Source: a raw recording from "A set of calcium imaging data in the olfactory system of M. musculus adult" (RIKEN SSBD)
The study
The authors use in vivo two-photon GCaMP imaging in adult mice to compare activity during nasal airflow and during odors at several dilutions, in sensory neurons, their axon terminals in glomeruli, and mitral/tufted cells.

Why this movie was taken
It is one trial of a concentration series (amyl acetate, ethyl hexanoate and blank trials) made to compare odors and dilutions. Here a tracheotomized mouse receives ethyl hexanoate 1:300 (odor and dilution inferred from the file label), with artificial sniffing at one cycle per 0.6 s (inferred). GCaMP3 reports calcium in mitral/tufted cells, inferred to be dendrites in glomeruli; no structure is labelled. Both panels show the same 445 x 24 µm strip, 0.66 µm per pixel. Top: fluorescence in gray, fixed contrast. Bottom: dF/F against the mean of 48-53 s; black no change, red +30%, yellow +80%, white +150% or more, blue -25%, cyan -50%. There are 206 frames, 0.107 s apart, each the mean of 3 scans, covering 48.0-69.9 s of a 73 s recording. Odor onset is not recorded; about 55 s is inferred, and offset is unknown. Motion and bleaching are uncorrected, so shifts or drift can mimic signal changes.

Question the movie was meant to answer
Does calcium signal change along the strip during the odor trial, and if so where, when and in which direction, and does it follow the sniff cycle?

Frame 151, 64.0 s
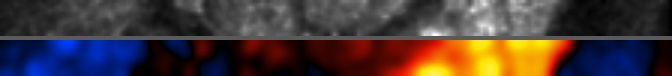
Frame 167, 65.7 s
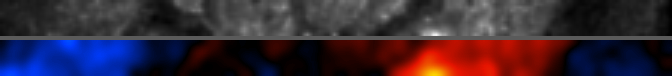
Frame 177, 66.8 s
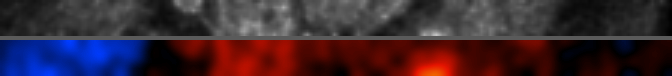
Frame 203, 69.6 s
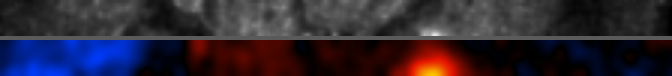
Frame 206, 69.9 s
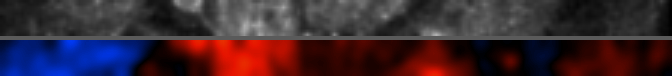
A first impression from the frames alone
Post-odor silence: tuft calcium falls 17-18% below rest and the sniff rhythm disappears for at least 6 s. Seen: after its response collapses by 63.4 s, the end glomerulus falls to 13% below baseline by 64.0 s, then stays 16-18% below to the end, almost without 0.6 s pulses. The border is sharp and its dendritic texture remains. Its inner neighbour returns to baseline and pulses more strongly. Established: airflow alone can drive sensory neurons. Inference: losing the mean level and the rhythm together suggests that the undershoot exposes the share of resting tuft calcium that tonic or airflow input normally supplies. Adapted axons, lasting presynaptic inhibition or postsynaptic inhibition could each remove it. A flat floor is more like a removed input than a decaying afterpotential.

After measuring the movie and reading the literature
After strong odor, one glomerulus goes quiet
In one mouse, after both of two ethyl hexanoate trials, the dendrites of a single olfactory glomerulus fell about 15-17% below their resting calcium level and lost most of their sniff-by-sniff pulses for at least six seconds, while the next two glomeruli kept pulsing.

The mechanism cannot be tested here: there is no axon, glutamate, drug or airflow-off recording. What is seen is this. At rest, G1, the end glomerulus, pulses with each artificial sniff (1.67 Hz). Ethyl hexanoate 1:300 excites it strongly. When the response ends, its dendritic calcium passes below rest at 63.5 s and stays at -16.5 to -17.2% to the end, without recovery; sniff pulses shrink to 11% of their resting size, in 10 of 10 blocks across the tuft. At 1:2700 it repeats: -14 to -16%, 28% of rhythm left. So 2 of 2 exciting trials show it, and 0 of 3 trials that did not strongly excite G1. Neither mean nor amplitude overlaps any of 294 resting windows pooled from five movies, though those windows overlap one another.

Raw-data handling is unlikely to have produced it. The gap stays at zero, G2 and G3 keep their rhythm, texture and position hold, and the blank shows no such drop. Frame averaging lowers pulses equally before and after. The excerpt ends at 69.9 s, so full duration is unknown, and depth depends on an unknown detector offset.

Several measurements speak against a broad claim. Of 11 strongly excited region-trials, 9 end above baseline; G2, once excited more than G1, never undershoots. This is one glomerulus in one mouse, and the dose trend is one trial each. The first reader's argument from flatness fails: amyl acetate 1:100 takes G1 to -15% with a quarter of its rhythm during odor, and the blank itself lowers it by 8%. A low flat level does not tell which route led there. The spatial match between floors is weak evidence, because the blank's dip resembles them too. During ethyl hexanoate, G3 loses its rhythm (0.4 against 3.8%) while its mean falls only 2%, so rhythm and mean can separate.

Reduced resting sensory drive remains the leading inference, because published mitral/tufted suppression usually accompanies reduced glutamate (PMC8059884) and habituation is largely peripheral (PMC4585128). Postsynaptic inhibition is not excluded.

The source paper was not available. The nearest paper opened, PMC13066794, already reports that glomeruli active during odor are suppressed for seconds afterward in awake mice. What is left as new is the joint near-loss of airflow rhythm and tonic calcium in one glomerulus. The deciding tests are sensory-axon or glutamate imaging in G1 after ethyl hexanoate, and stopping airflow at rest to see whether calcium falls to the same level.

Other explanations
1. Postsynaptic: lasting GABA inhibition or calcium-activated afterhyperpolarization of the tufts (about 28%). For: flat, glomerulus-bounded drop; amyl acetate shows a similar level reached another way. Against: a decaying afterpotential should recover, but slopes are +0.09 and -0.59 %/s over more than 5 s; published suppression usually tracks glutamate. Not excluded.
2. Residual odor or delivery air suppressing G1 (about 9%). For: the blank lowers G1 by 8% at 56.5-61 s (rhythm 3.6 against 5.5%); three regions outlast presumed offset at 1:300. Against: at 1:2700 the undershoot begins about 1 s after presumed offset, although the odor excites G1 throughout delivery.
3. Focus, motion, bleaching (about 2%). Against: negligible shift, preserved texture, flat gap, rhythmic neighbours, repeat in the matching odor.
4. Indicator or averaging (about 1% as sole cause). Three-scan averaging lowers sniff amplitude equally before and after, and G2/G3 keep theirs. Low GCaMP3 sensitivity at low calcium could still exaggerate flatness and rhythm loss; this was not testable.

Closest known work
PMC13066794 (opened, passages read): nearest. Same: two-photon calcium in mouse mitral/tufted glomerular dendrites, 5 s odors; ON-responding glomeruli are suppressed in the OFF period, and OFF patterns persist for seconds. Differs: awake, freely breathing, GCaMP6f, population analysis; passages read do not report loss of an airflow-locked sniff rhythm. That paired loss in one glomerulus is what is left as new here.
PMC8059884 (opened): suppression below baseline usually reflects reduced glutamate; during odor, not an after-odor floor.
PMC4585128 (opened): weaker test responses for minutes after 30 s odor; not resting level or rhythm.
PMC6597857 (opened): artificial inhalation, clean-air responses; no post-odor silence in passages read.
PMC5951802 (opened): habituation during long odor; no undershoot in passages read.
PMC3578271, PMC6397952, PMC7335155, PMC4219419, PMC8369031: opened in passages; context only.

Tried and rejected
Focus shift, motion, bleaching, duplicate frames, saturation. First dF/F decoding used a wrong red knee, replaced; negative values barely changed. Complete loss of rhythm: 11% and 28% remain. Rhythm moved to another frequency: no. Flat floor as evidence for removed input: a similar level is reached during amyl acetate. Spatial match as evidence of a shared floor: weak, since floors correlate at 0.93 and 0.73 with amyl acetate but also 0.64 and 0.31 with the blank's dip. General rule that excitation causes undershoot: 9 of 11 region-trials go against it.

